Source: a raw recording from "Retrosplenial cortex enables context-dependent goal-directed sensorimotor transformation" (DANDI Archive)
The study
Thirsty head-fixed mice learn to lick for water within 1 s of a 3 ms deflection of one whisker, but only while one of two background noises plays (alternating every 20 trials); licking after a 10 ms tone is always rewarded. The study asks how context changes cortical activity from sensation to movement.

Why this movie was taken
One of many routine recordings, not chosen for its content. Awake mouse, left dorsal cortex through the cleared skull; single cells not resolved. GCaMP6f in layer 2/3 excitatory neurons (line inferred; the file says GFP): brighter means more population calcium, but blood volume and movement also alter brightness. One dF/F panel, -2.7% (black) to +6.9% (white), each pixel's 25th percentile subtracted, no haemodynamic correction. Anterior right, lateral up, midline at bottom; top right corner outside the brain. 200 frames, 0.15 s each (15 raw frames averaged), 0-29.85 s, near the session's end; pixels 27.8 µm. Pink noise (whisker not rewarded). Events: whisker 2.9 s, no-stimulus trial 13.4 s, tone 22.3 s; no lick response to any. Other movements not listed. Approximate atlas positions (x, y %): whisker S1 (36,42), S2 (34,26), auditory (26,18), whisker M1/M2 (70,81), retrosplenial (43,90).

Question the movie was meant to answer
Does brightness change around the whisker, no-stimulus and tone times, or at other times, and if so where and for how long?

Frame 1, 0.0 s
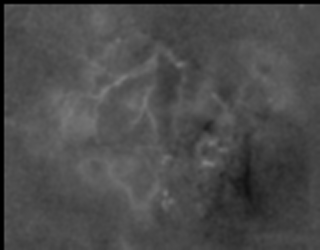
Layer 2/3 excitatory neurons across the left dorsal cortex report their pooled activity here through GCaMP6f: when many fire together, calcium enters and fluorescence rises, then decays over hundreds of milliseconds. From other work, a whisker deflection reaches whisker S1 and S2 through brainstem and thalamus, then spreads to whisker motor cortex, while a tone first engages auditory cortex. Licking and spontaneous whisking or body movement can recruit much wider territory. Pink noise tells this mouse that whisker deflection is unrewarded, whereas the tone still earns water, so the coming events probe sensory responses when no lick response follows.

No stimulus has arrived yet, and most of the cortex sits near its low-activity baseline. Medial frontal cortex around whisker M1/M2 is darkest, below its own baseline, which fits a local lull in firing or more light absorbed by blood. Cortex just posterior to whisker S1 is only faintly brighter, as is a lateral frontal patch. Branching surface vessels stand out brighter than the tissue; they probably hold less absorbing blood than at baseline or have shifted slightly, so I would not read them as neural. The small sharp spots medially are likewise too punctate for population activity. The mouse is probably quiet, though its movements are not recorded here.

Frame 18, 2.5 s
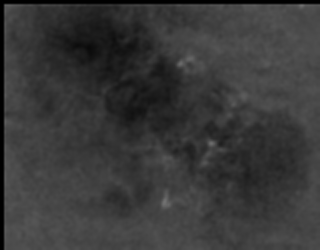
Before any stimulus, the cortex produces spontaneous bouts of population activity, so brightening here does not need a whisker or tone. Neurons in cortex posterior to whisker S1 (probably visual or parietal association) and just anteromedial to it (probably limb S1) brighten at 0.5 s, and the posterior patch then fades. The largest bout peaks at 1.8 s, when limb S1 reaches nearly 4% and whisker S1 about 2.5% above baseline, while medial frontal cortex climbs from about 1% below baseline to just above it. By 2.1 s whisker S1 has subsided and limb S1 persists more weakly. These shifting, sub-second patches fit local recurrent and long-range excitation, perhaps with small unrecorded movements. A ringed patch at the lateral frontal edge also brightens, but its sharp outline suggests a feature of the skull or window that moves, so I would not read it as firing.

By 2.5 s the bout has gone, and auditory cortex, S2 and whisker S1 lie 1–2% below baseline. A fall within 0.4 s is plausible for GCaMP6f after firing stops, perhaps as arousal changes. However, the vessel pattern fades too, so brain movement or blood volume may contribute. Medial frontal cortex has also dropped back below baseline. The whisker stimulus will therefore arrive on a depressed sensory baseline.

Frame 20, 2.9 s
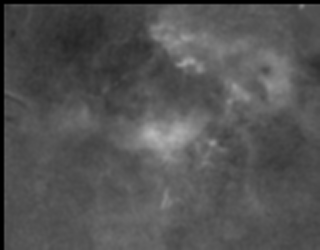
Population activity jumps within one 0.15 s step, but mostly outside the whisker pathway. Probable limb S1, anteromedial to whisker S1, brightens most, by about 3.6%, with smaller rises across the rest of the cortex, including the patch posterior to whisker S1. Whisker S1 only climbs back toward baseline, while S2 and auditory cortex stay below it. A deflection this recent should first drive whisker S1 and S2, so this looks less like a whisker response than a return of the limb pattern of the earlier spontaneous bouts.

Limb S1 and a strip along the anterolateral margin were already rising slightly at 2.7 s, before the stimulus, which suggests that a movement or a spontaneous bout was starting. That strip lies lateral to tongue/jaw S1 and has a speckled edge, and the ringed lateral frontal patch brightens with it, so both may be brain shift rather than firing. Fresh paired light and dark vessel edges at the posterior margin also suggest a slight shift, consistent with movement. However, this frame's averaging window holds at most about the first 0.1 s after the whisker moved, so a GCaMP6f response could still be building, and a small whisker contribution cannot be excluded.

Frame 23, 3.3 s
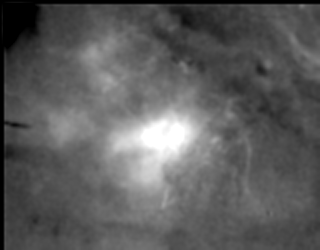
Whisker S1 and S2 probably answer the deflection at 3.0 s, one step after it, before limb cortex takes over. In that 0.15 s step whisker S1 gains about 1.1% and S2 about 0.7%, while limb S1 stays level and tongue/jaw M1, whisker M1/M2 and retrosplenial cortex fall by 0.6–0.7%. General arousal or a movement signal should lift these areas together, and no earlier step here raises both whisker areas so selectively. In other work a single whisker deflection evokes foci in whisker S1 and S2, followed by a brief fall in tongue/jaw cortex (PMC8285666). Still, both areas were already recovering from a depressed baseline and this is one trial, so the response is probable rather than certain.

Limb somatosensory cortex then drives most of the activity, probably because the mouse has begun a limb or body movement. Limb S1 climbs from about 3% to the top of the scale by 3.3 s, and activity spreads posteriorly and medially into probable trunk or hindlimb cortex. Touch and proprioceptive feedback plus local recurrent excitation could build such a signal. Auditory cortex and the patch posterior to whisker S1 also rise, while whisker M1/M2 stays low, so from here the whisker response can no longer be separated. The posterolateral edge and a posterior vessel turn sharply dark, supporting brain movement, which may distort amplitudes there.

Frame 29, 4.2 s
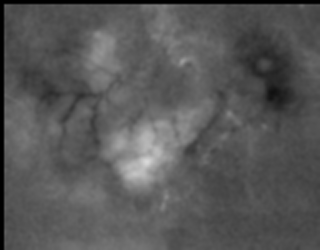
Limb somatosensory cortex reaches its peak and then starts to subside, probably as the limb or body movement ends. Its activity saturates the scale from 3.3 to 3.8 s while spreading into probable trunk or hindlimb cortex, then drops steeply. By 4.2 s the strongest remainder, still about 4%, lies in that posteromedial territory, perhaps because feedback from the trunk or hindlimb outlasts that from the forelimb. The posterolateral edge loses its dark artefact by 3.8 s, which fits the brain settling.

A patch between S2 and auditory cortex peaks around 3.6–3.8 s at about 3.5%, fades by 4.1 s, and partly persists. Whisker S1 also reaches nearly 3%, but no more than the cortex around it, and whisker M1/M2 rises only to about 1%. This late, shared rise more likely reflects movement or arousal than first-pass whisker input.

Surface vessels around limb and whisker S1 darken from about 3.9 s, a second after activity began. They probably dilate through neurovascular coupling, and the extra absorbing blood may exaggerate the fall. The ringed lateral frontal patch turns from bright to dark from 3.5 s while keeping its outline, which fits a shifted skull or window feature better than local firing.

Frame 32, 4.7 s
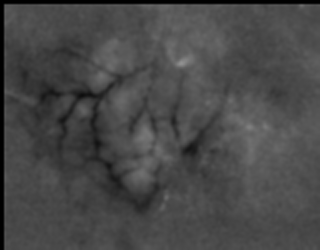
The limb and trunk bout is now ending while the blood supply it recruited is still increasing. Activity in probable trunk or hindlimb cortex drops from about 4% at 4.2 s to under 1% at 4.7 s, leaving only weak islands. GCaMP6f decay after firing stops could produce most of this fall. Meanwhile the surface vessels around whisker and limb S1 darken progressively into a sharp branching tree, nearly two seconds after activity began. That delay supports neurovascular dilation, and the dark rim posteromedial to the trunk patch is probably partly blood too, so apparent inhibition there would be unsafe to infer.

The ringed lateral frontal patch behaves differently: its darkness largely recovers by 4.5 s, while vessels elsewhere keep darkening. This argues against local blood and fits the brain settling back after the movement. Frontal cortex lateral to whisker M1/M2, around tongue/jaw M1 and anterolateral motor cortex, brightens faintly, and the patch near S2 fades, with no fresh focus in whisker S1.

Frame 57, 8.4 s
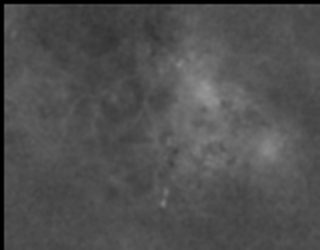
The cortex starts new bouts seconds after the whisker deflection, so they probably reflect movement or internal state rather than a lingering sensory response. Trunk or hindlimb cortex flares again at 5.1 s, jumping from below baseline to about 2.5% in one step, and is quiet by 5.7 s, so the earlier bout was not simply decaying GCaMP6f. Tongue/jaw S1 and M1 and anterolateral motor cortex then brighten together from 6.6 to 7.1 s. Tongue/jaw S1 fires again at 7.7–7.8 s and at 8.3–8.4 s, when weaker foci join in frontolateral cortex; between these flashes, at 8.0–8.1 s, tongue/jaw M1 falls up to 1.4% below baseline. This sub-second alternation in face areas fits mouth or face movements, or spontaneous activity. Whisker S1 forms no strong focus.

Probable visual cortex darkens diffusely from 4.8 to 6.0 s, then recovers by 6.6 s. Delayed capillary filling or reduced firing could explain this. Meanwhile the vessel tree around whisker S1 loses its darkness by 6.6 s and turns faintly bright, so the functional hyperaemia is ending. The anterior vessel clears later, between 5.8 and 6.6 s, and returning blood volume may add slightly to the frontal rise.

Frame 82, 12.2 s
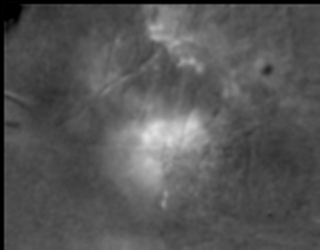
Limb somatosensory cortex launches another large bout with no stimulus, probably because the mouse moves again. Limb S1 lights up by 11.6 s; by 12.2 s it has intensified to about 5%, with probable trunk or hindlimb cortex joining it. A weaker patch near S2 brightens too. This repeats much of the post-whisker sequence, including the dark posterolateral edge, so the late S2–auditory rise after a limb bout need not come from a whisker. The ringed lateral frontal patch brightens at 11.6 s and fades by 12.2 s as before the first bout. Paired vessel edges and the sharp bright anterolateral margin indicate brain shift, so I would not read that margin or the ring as firing.

Earlier, tongue/jaw S1, tongue/jaw M1 and anterolateral motor cortex fall well below baseline by 9.0 s, while a limb-to-trunk strip brightens briefly to nearly 3% at 8.7 s. The frontal trough lasts past 9.6 s and clears by about 10.4 s. Its abrupt onset suggests firing stopped; its persistence may include blood recruited by the preceding tongue/jaw bouts. Cortex posterior to whisker S1 brightens modestly around 9.2 s and again at 10.2 s.

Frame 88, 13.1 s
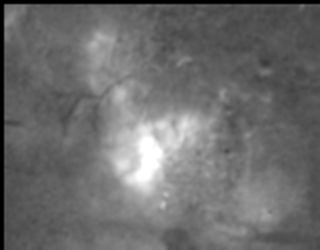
Limb somatosensory cortex carries this unstimulated bout to a second, stronger phase, probably as the movement continues or recruits another body part. Its activity is fairly steady until 12.8 s, then the peak jumps posteromedially into probable trunk or hindlimb cortex, which saturates the scale at 12.9–13.1 s. Medial frontal cortex, at or just anterior to whisker M1/M2, brightens from 12.6 s, most clearly at 12.9 s. Premotor activity or feedback from sensory cortex could explain this, but it follows the start of the limb bout.

Whisker S1 forms a modest focus from 12.8 s, while the patch spanning S2 and auditory cortex persists. With no deflection, self-generated whisking or wider arousal is likely, so such a focus alone cannot identify a whisker response.

The sharp anterolateral margin disappears abruptly at 12.8 s as paired vessel edges appear, supporting brain shift. The vessel beside whisker S1 stays dark after those edges weaken, consistent with renewed dilation. The no-stimulus trial will begin amid ongoing activity.

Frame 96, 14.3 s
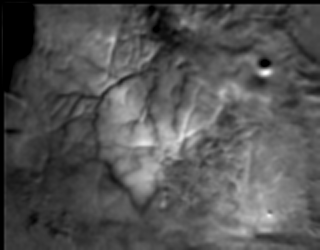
Activity already under way spreads from trunk and limb cortex into whisker areas through the no-stimulus trial, and then the whole dorsal cortex brightens, so the mouse is probably whisking and moving its body. Probable trunk cortex peaks at 13.2 s, gaining a posterior focus, then drops by 13.5 s. Meanwhile whisker S1 sharpens, the S2–auditory patch widens and medial frontal cortex around M1/M2 brightens. Limb S1 surges again at 13.7–13.8 s, when whisker S1 exceeds 5% and half the cortex lies at least 2.5% above baseline. Self-generated touch feedback, motor–sensory exchange or arousal could link them, though movement alone raises fluorescence by about 1% even in calcium-blind GFP mice (PMC12119086). The whisker S1 rise had begun before trial onset, so nothing here needs a stimulus.

By 14.3 s limb, whisker and S2–auditory signals have fallen steeply, while medial frontal cortex stays elevated. The vessel tree darkens sharply after 13.8 s, over two seconds into the bout, consistent with dilation. Darkening of probable visual cortex may also be blood. However, paired vessel edges and a returning dark posterolateral margin show a larger brain shift, so the amplitudes of these falls are unreliable.

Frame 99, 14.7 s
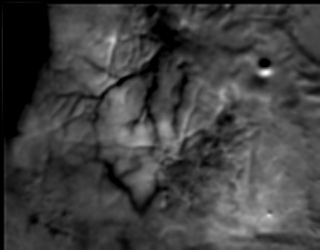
The movement-linked bout weakens about a second after the no-stimulus trial began, but whisker and limb cortex do not fall silent together. Whisker S1 and the S2–auditory territory brighten slightly again at 14.4 s. At 14.6 s a small focus in probable limb S1 stands out, then everything dims by 14.7 s, although limb and whisker S1 remain about 1.5% above baseline. Intermittent whisking or limb contact could sustain these remnants. Medial frontal cortex around M1/M2 fades slightly, from about 2.4% to below 2%, so motor-related drive may be waning too.

The vessel tree keeps darkening, especially at 14.6–14.7 s, so dilation is probably outlasting the peak that recruited it. Cortex between limb S1 and medial frontal cortex darkens patchily, and blood or reduced firing could each explain that. The brain is still shifting: the posterolateral dark margin retreats at 14.4 s, then expands, and paired vessel edges weaken before returning in full at 14.7 s. Both the brief S2–auditory rise and the dimming at 14.7 s may therefore be partly motion.

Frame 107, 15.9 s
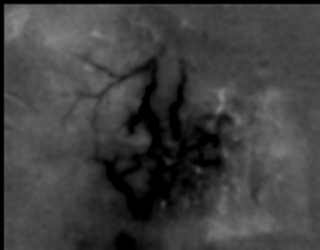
Limb and trunk cortex fire one more burst and then stop. By 15.2 s limb S1 has brightened again, with whisker S1 and a focus near S2 and auditory cortex, although these gains appear just as the brain shift eases and may be partly motion. The limb and trunk signal stays up through 15.3–15.5 s, well below its earlier peak, probably from a last body movement with some whisking. Paired vessel edges nearly vanish by 15.2 s, return weakly at 15.5 s and clear by 15.8 s, suggesting that the brain shifts again, then settles.

Limb and trunk signals collapse between 15.5 and 15.8 s, fast enough for GCaMP6f decay after firing stops. Weak activity remains at the medial edge of whisker S1 and in medial frontal cortex. By 15.9 s vessels around limb S1 look broader and much darker, and tissue between them falls below baseline. Dilation after this long bout probably dominates, unmasked as fluorescence falls, so inhibition cannot be inferred.

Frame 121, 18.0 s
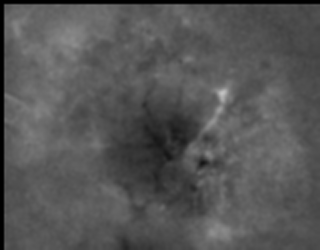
The blood supply recruited by the long limb bout crests and then drains, while no large new bout starts. From 15.9 s the darkness fills the tissue between the vessels in limb S1, probably as capillaries fill after the surface arteries have dilated, and it is most extensive at 16.5 s. Outlying branches are already thinning by 16.6 s, most of the tree fades by 17.4 s, and a diffuse shadow over limb S1 and medial whisker S1 still lingers at 18.0 s. This slow, vessel-led recovery supports hyperaemia over inhibition, though low firing could add to it. From 17.0 s the vessel anterior to limb S1 brightens along its length, perhaps by narrowing or emptying past baseline, or because the brain has settled in a slightly different position.

Nearly the whole cortex dips at about 16.5 s, when auditory cortex and whisker S1 fall 1% or so below baseline, probable visual cortex nearly 2%, and medial frontal cortex only back to baseline. This could reflect a lull in firing as movement stops, or blood. Frontal and auditory areas are back above baseline by 17.4 s, and at 18.0 s auditory cortex and medial frontal cortex stand 1–1.5% above it.

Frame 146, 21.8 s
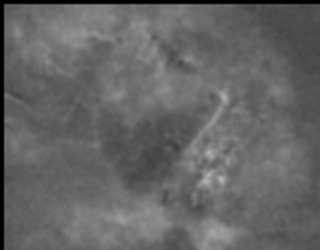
Limb cortex stays quiet while auditory, whisker, face and midline areas restart in brief bouts, before any tone, so the mouse is probably whisking, moving its face or shifting in arousal without a large body movement. Auditory cortex reaches about 3.3% at 18.9 s with no tone, along with a small focus between whisker and tongue/jaw S1, and subsides by 19.8 s. Whisker S1 forms a modest focus at 20.6 s and fades by 21.3 s, when tongue/jaw M1 flashes to nearly 3%. Retrosplenial cortex also rises by 20.6 s and stays up, alongside the persistent medial frontal signal. A rise in auditory cortex alone will therefore not identify a tone response.

The dark vessel tree over limb S1 is nearly gone by 19.8 s, yet a smooth, sharply bounded shadow remains at 21.8 s. Limb cortex has been back at its own baseline since about 18.3 s, so the shadow marks an area that stays there while the cortex around it runs about 1% higher. Low limb firing is enough to explain that, and slow capillary or venous clearance may add. The vessel anterior to limb S1 remains 2–3% bright, so whatever brightened it has not reversed.

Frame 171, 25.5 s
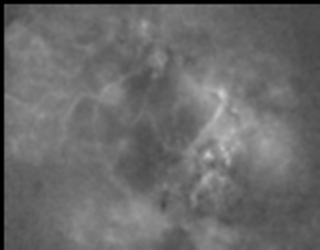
Cortex brightens widely but modestly just before the tone, so this rise cannot be a sound response. Auditory-side cortex, whisker S1 and limb-to-trunk cortex are already climbing at 22.1 s, and by 22.2 s auditory and retrosplenial cortex reach about 3%. After the tone at 22.3 s auditory cortex and whisker S1 fall; only trunk cortex edges higher, to 3% at 22.5 s. Arousal or a small movement fits this breadth. A small tone response could be hidden in the decline, but none stands out. The limb shadow fills in within 0.5 s, as limb neurons rejoining the shared activity would produce.

By 22.9 s this activity has subsided and whisker S1 lies slightly below baseline. The depression then shifts to probable visual cortex by 23.7–24.3 s; reduced firing or blood could explain it.

At 24.9 s, about 2.6 s after the tone, tongue/jaw S1 fires strongly, to about 5%, with tongue/jaw M1 and anterolateral motor cortex. This is too late for a first-pass sound response; a face movement, perhaps late licking, is more likely. Tongue/jaw M1 peaks slightly later, at 25.4 s; by 25.5 s tongue/jaw S1 has mostly collapsed, the motor patch persists more strongly, and visual cortex has recovered.

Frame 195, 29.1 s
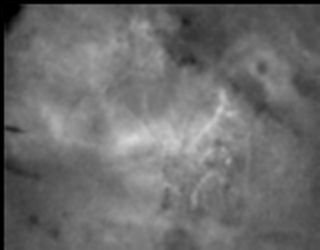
Limb and trunk cortex starts another bout about five seconds after the tone and surges nearly seven seconds after it, probably because the mouse moves its body again. First, tongue/jaw M1 and a spot just medial to tongue/jaw S1 flash at 26.0 s and 26.3–26.6 s, as brief face movements might produce. At 26.7–26.9 s these areas lose their signal, and cortex between whisker and tongue/jaw S1 lights up instead, fading by 27.0 s. Limb and trunk cortex then brighten together at 27.5–27.6 s with cortex posterior to whisker S1, while tongue/jaw cortex stays at or below baseline until about 28 s. The limb patch leans toward frontal cortex at 28.5 s, while whisker S1 and S2 lie near baseline.

By 29.1 s limb and trunk cortex fire strongly, and whisker S1 and S2–auditory cortex climb from near baseline to about 2.5% within 0.6 s. Body feedback plus arousal could explain this breadth, and the rise is fast for blood clearance. However, sharp dark streaks posteriorly and a black posterolateral corner indicate a substantial brain shift, so the wider rise is partly suspect. The ringed lateral frontal patch brightens at 29.0 s, as it did around earlier shifts.

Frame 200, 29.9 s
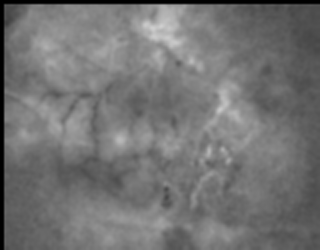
Limb cortex reaches its peak and then subsides, probably as a limb movement passes. Limb S1 fires hardest at 29.3–29.4 s, at about 5% and anterior to the trunk focus. Whisker S1 and S2–auditory cortex rise with it to about 3%, without an event, and the patch posterior to whisker S1 peaks slightly later, by 29.6 s. Limb and trunk signals then drop steeply, leaving a small focus at 29.9 s. The anterolateral margin brightens from 29.7 s, but tongue/jaw S1 does not rise with it. Because that speckled edge accompanied brain shifts before, I would not read it as face activity.

Single dark vessels sharpen behind whisker S1 from 29.6 s, about a second into the bout's main surge, as dilation would predict. In the ringed lateral frontal patch, the dark ring deepens and vanishes within 0.15 s, too fast for blood and more like motion.

Across this recording, the largest bouts follow no consistent stimulus timing. The brief, selective step in whisker S1 and S2 at 3.0 s is a probable whisker response, whereas the tone evokes none that can be separated.

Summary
Layer 2/3 excitatory neurons report pooled activity through GCaMP6f, superimposed on changes in blood volume and brain movement. The cortex produced spontaneous patches from 0.5 s, before any stimulus, then repeated bouts centred on limb and probable trunk cortex. The first jumped at 2.9 s, saturated at 3.3–3.8 s and faded by 4.7 s; whisker S1 and S2 stepped up briefly at 3.0 s. Weaker trunk and tongue/jaw bouts followed until 8.4 s. The longest ran from 11.6 to about 15.5 s, spreading from limb to trunk, then whisker S1 and medial frontal cortex, with the whole cortex brightest at 13.8 s. Tongue/jaw sensory and motor cortex fired at 24.9–26.6 s, and limb and trunk cortex again at 29.1–29.4 s. Limb, trunk and face movements probably drive these sequences, but behaviour is not recorded here. Surface vessels darkened one to two seconds into large bouts, as neurovascular dilation would predict. A ringed lateral frontal patch and the anterolateral margin changed with brain shifts and are probably not neural.

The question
Partly answered: brightness changes around all three times, but only one change is probably stimulus-evoked. At 3.0 s, one step after the whisker moved, whisker S1 rose 1.1% and S2 0.7% while limb cortex stayed level and frontal areas fell. No other step in the recording was so selective, and it matches the known pattern (PMC8285666); it stayed distinct for about 0.3 s before the limb bout, which lasted until about 4.7 s, engulfed it. The no-stimulus trial fell inside a bout already large at 13.1 s, so large activity needs no whisker or tone. The tone followed a broad, modest rise that began at about 22.1 s, peaked around 22.2–22.5 s and was gone by 22.9 s; auditory cortex fell after the tone and had been as bright at 18.9 s without one. Comparable or larger changes occurred elsewhere, including 24.9 and 29.3 s. One trial per event limits certainty. A calcium-insensitive GFP mouse from this dataset also brightened by 1–2% across cortex, and more medially, around a rewarded whisker trial, so broad rises here may not be neural.

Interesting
1. The whisker step came with no lick and during unrewarded noise, on a depressed baseline and beside a larger limb bout. It suggests that sensory input still reached S1 and S2 without a response. Confidence is moderate; averaging many such trials sorted by movement on video would test it. The S2–auditory rise at 3.3–4.2 s recurred at 12.2–13.1 s without a stimulus, so it is more likely body-related or self-made sound.

2. Limb activity moved toward trunk cortex at 3.3–4.2 and 12.2–13.1 s, but near 29.3 s limb S1 peaked anterior to the trunk focus. The order may reflect which body part moves, or internal propagation. Confidence is moderate; pose tracking, and blocking sensory feedback, could separate these.

3. After the longest bout, limb cortex returned to its own baseline by about 18.3 s and stayed there until 21.9 s while surrounding cortex ran about 1% higher, leaving a sharp-edged shadow that filled within 0.5 s. Reduced limb firing is a simple explanation; residual blood may add. Separately, the vessel anterior to limb S1, dark at 4.2 s, stayed bright for most of the time from 17 s to the end, perhaps narrowed or displaced. Both interpretations are tentative; haemodynamic-corrected imaging with electrophysiology and direct vessel-diameter measurements would test them.

